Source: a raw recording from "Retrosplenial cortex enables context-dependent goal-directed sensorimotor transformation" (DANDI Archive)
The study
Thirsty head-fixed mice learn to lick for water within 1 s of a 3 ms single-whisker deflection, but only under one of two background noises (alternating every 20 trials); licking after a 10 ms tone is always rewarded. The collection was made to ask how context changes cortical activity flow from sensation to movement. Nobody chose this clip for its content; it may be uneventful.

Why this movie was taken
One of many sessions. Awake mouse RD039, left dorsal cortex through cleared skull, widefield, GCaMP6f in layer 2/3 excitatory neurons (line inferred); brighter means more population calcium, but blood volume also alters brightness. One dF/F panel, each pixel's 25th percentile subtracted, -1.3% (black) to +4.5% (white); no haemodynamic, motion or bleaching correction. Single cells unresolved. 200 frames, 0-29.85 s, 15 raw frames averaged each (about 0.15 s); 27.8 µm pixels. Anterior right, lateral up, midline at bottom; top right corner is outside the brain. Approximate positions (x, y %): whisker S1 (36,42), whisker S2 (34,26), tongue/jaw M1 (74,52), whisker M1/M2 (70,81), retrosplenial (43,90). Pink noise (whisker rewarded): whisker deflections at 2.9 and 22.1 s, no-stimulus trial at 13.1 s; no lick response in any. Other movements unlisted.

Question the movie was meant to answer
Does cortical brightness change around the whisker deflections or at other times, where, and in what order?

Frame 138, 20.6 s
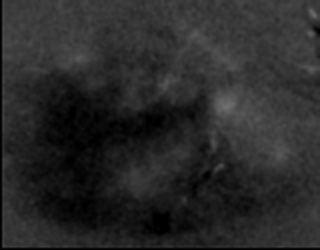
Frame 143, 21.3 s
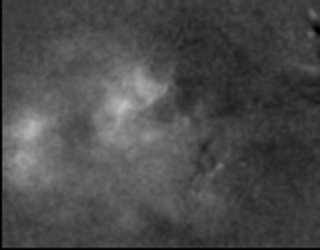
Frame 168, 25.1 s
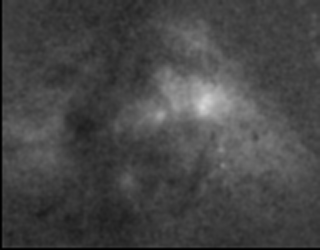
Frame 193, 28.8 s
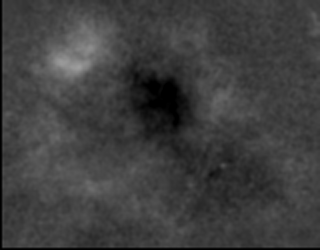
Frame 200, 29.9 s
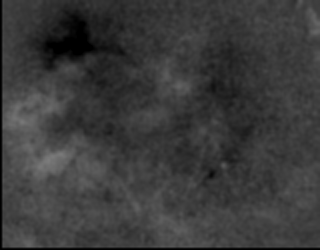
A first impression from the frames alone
Facial somatosensory zone switches on about five times at 0.3-0.5 s spacing, with its peak shifting between flashes. Seen: the notes record brightenings at 26.4, 26.7, 27.2, 27.6 and 27.9 s, and the sheets show the peak clearly farther forward at 27.2 than at 26.4 s. This spacing is close to the fastest rhythm that 0.15 s frames can represent. Inference: the flashes may be bouts of facial movement, breathing-linked input, an intrinsic few-hertz rhythm, or a faster rhythm that is aliased. Averaging 15 raw frames would strongly attenuate licking or whisking rates. The shifting peak suggests neighbouring face territories taking turns rather than one area pulsing.

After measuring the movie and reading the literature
Brief paired flashes in face and frontal cortex
A small patch of mouse cortex, probably serving the mouth or face, lit up five times in about two seconds, each time together with a patch in frontal cortex, but the movie is too slow to show a true rhythm and no face movement record was available to give a cause.

Cause and rhythm could not be tested: no face video, lick trace, respiration or raw 100 Hz frames were available.

What is seen: in an awake mouse, with no stimulus nearby and no lick response recorded, a patch in front of whisker S1/S2 brightened five times between 26.4 and 27.9 s. Zone-mean peaks are 1-2.4% dF/F; off-brain signal stays at 0.1-0.17%. It is the strongest fast activity in that zone in the clip. Such runs are rare in surrogates (p about 0.003-0.005, post hoc), though a looser criterion gave p=0.086.

The focus moves about 20 pixels forward in one of five flashes, with a smaller shift in another, then returns, well beyond noise. Subsites mostly rise together without a consistent lag, so "taking turns" overstates it.

Averaging matters. Peaks 2-3 frames apart are what irregular, unresolved events also give in 0.15 s bins. Shuffling the event frames gives equally long runs in 9.5% and as sharp a peak in 21%. About 4 Hz could fold to 2.6 Hz; steady 6.5-7 Hz licking could not. Averaging could therefore create the apparent rhythm, but not five focal brightenings.

The first reader missed that a frontal patch near the ALM point peaks at 5 of 5 flashes (r=0.98; partial 0.95; no time-shifted segment matches). Outside the event the link is looser: partial 0.42, with 10 of 17 zone peaks matched. It exceeds its null in 4 of 4 other GCaMP movies and is absent in 1 of 1 GFP control, although in one of the four it is not focal. Calcium is favoured; fast zone power in the other GCaMP movies exceeds the single GFP animal only 1.5-3.6 times, and blood volume was not corrected.

Identity is inferred. Assuming displayed 27.8 µm pixels, the zone sits near published tongue-jaw S1. Against a pure tongue-jaw circuit, the atlas tjM1 point does not follow the flashes, while whisker M1/M2 and S1 partly do. A burst of face sensorimotor activity with unlisted movement is the best reading (about 60%); whisking, breathing or an intrinsic rhythm remain possible.

The train recurs in 0 of 5 other movies. The nearest known result is the evoked tjS1-tjM1 pair of Mayrhofer et al.. The source reports averages and orofacial correlations, not such events, in the passages read. New here is one example: real, probably ordinary.

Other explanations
1. Intrinsic few-hertz rhythm (about 15%). For: near-regular spacing, event spectral peak near 2.6 Hz. Against: shuffling the event frames gives equally long runs in 9.5% and as sharp a peak in 21%; no distinct whole-clip peak.

2. Aliased faster rhythm (about 10%, overlaps the movement account). About 4.07 Hz would fold to 2.6 Hz with gain 0.49. A steady 6.5-7 Hz lick rhythm would have gain 0.03-0.05 and fold to 0.2-0.3 Hz, so it cannot itself produce this spacing.

3. Whisking or general arousal with broad sensorimotor drive (about 15%): supported by the wM1/M2 and wS1 co-variation. Untested.

4. Blood volume, heartbeat or motion (about 3-5%). Against: off-brain trace flat during the event; focal maps; GFP fast zone power 0.029 against 0.187 here outside the event. Caution: the other GCaMP movies are only 0.044-0.105, i.e. 1.5-3.6 times the single GFP animal, and there was no haemodynamic correction.

5. Neighbouring territories taking turns: subsites mostly rise together (event r=0.57 posterior-anterior, 0.94 posterior-middle, 0.73 middle-anterior; best lag 0). Strict alternation is not supported; shifts within 0.15 s cannot be seen.

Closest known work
Nearest: PMC6859494 (Mayrhofer 2019; opened in passages). Tongue-jaw stimulation evokes widefield calcium in tjS1 and then tjM1 at 100-200 ms; tjS1 projects to tjM1; tjM1 neurons respond with small jaw movements. Same: a sensory and a frontal orofacial focus. Differs: evoked, not spontaneous; our frontal focus is nearer the ALM point than the atlas tjM1 point. Left as new: one five-flash example with a shifting sensory focus.

PMC8285666 (Esmaeili 2021; opened in passages): widefield delay activity largely correlates with movements; same areas, no flash trains in the passages read.

PMC5648115 (opened in passages): spontaneous GCaMP6 connectivity at 0.4-4 Hz, focal when awake; averages, not single bursts.

PMC3403600 (opened in full): respiration-linked LFP in awake barrel cortex; a candidate drive, not imaging.

PMC13313688 (source; opened in passages): orofacial seed correlations, no single events.

PMC9395246, PMC7179949: abstract openings only.

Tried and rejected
Duplicate frames and off-brain flicker: none. Whole-clip rhythm: no distinct peak. Regularity against shuffled event frames: not significant. Consistent posterior-to-anterior lag: none. Same train in other movies: 0 of 5. Purely local event: rejected, frontal peak at 5 of 5 flashes. Pairing with the atlas tjM1 point: not supported. Steady 6.5-7 Hz licking aliased to this spacing: excluded by arithmetic. Vascular origin: disfavoured, one GFP animal only.

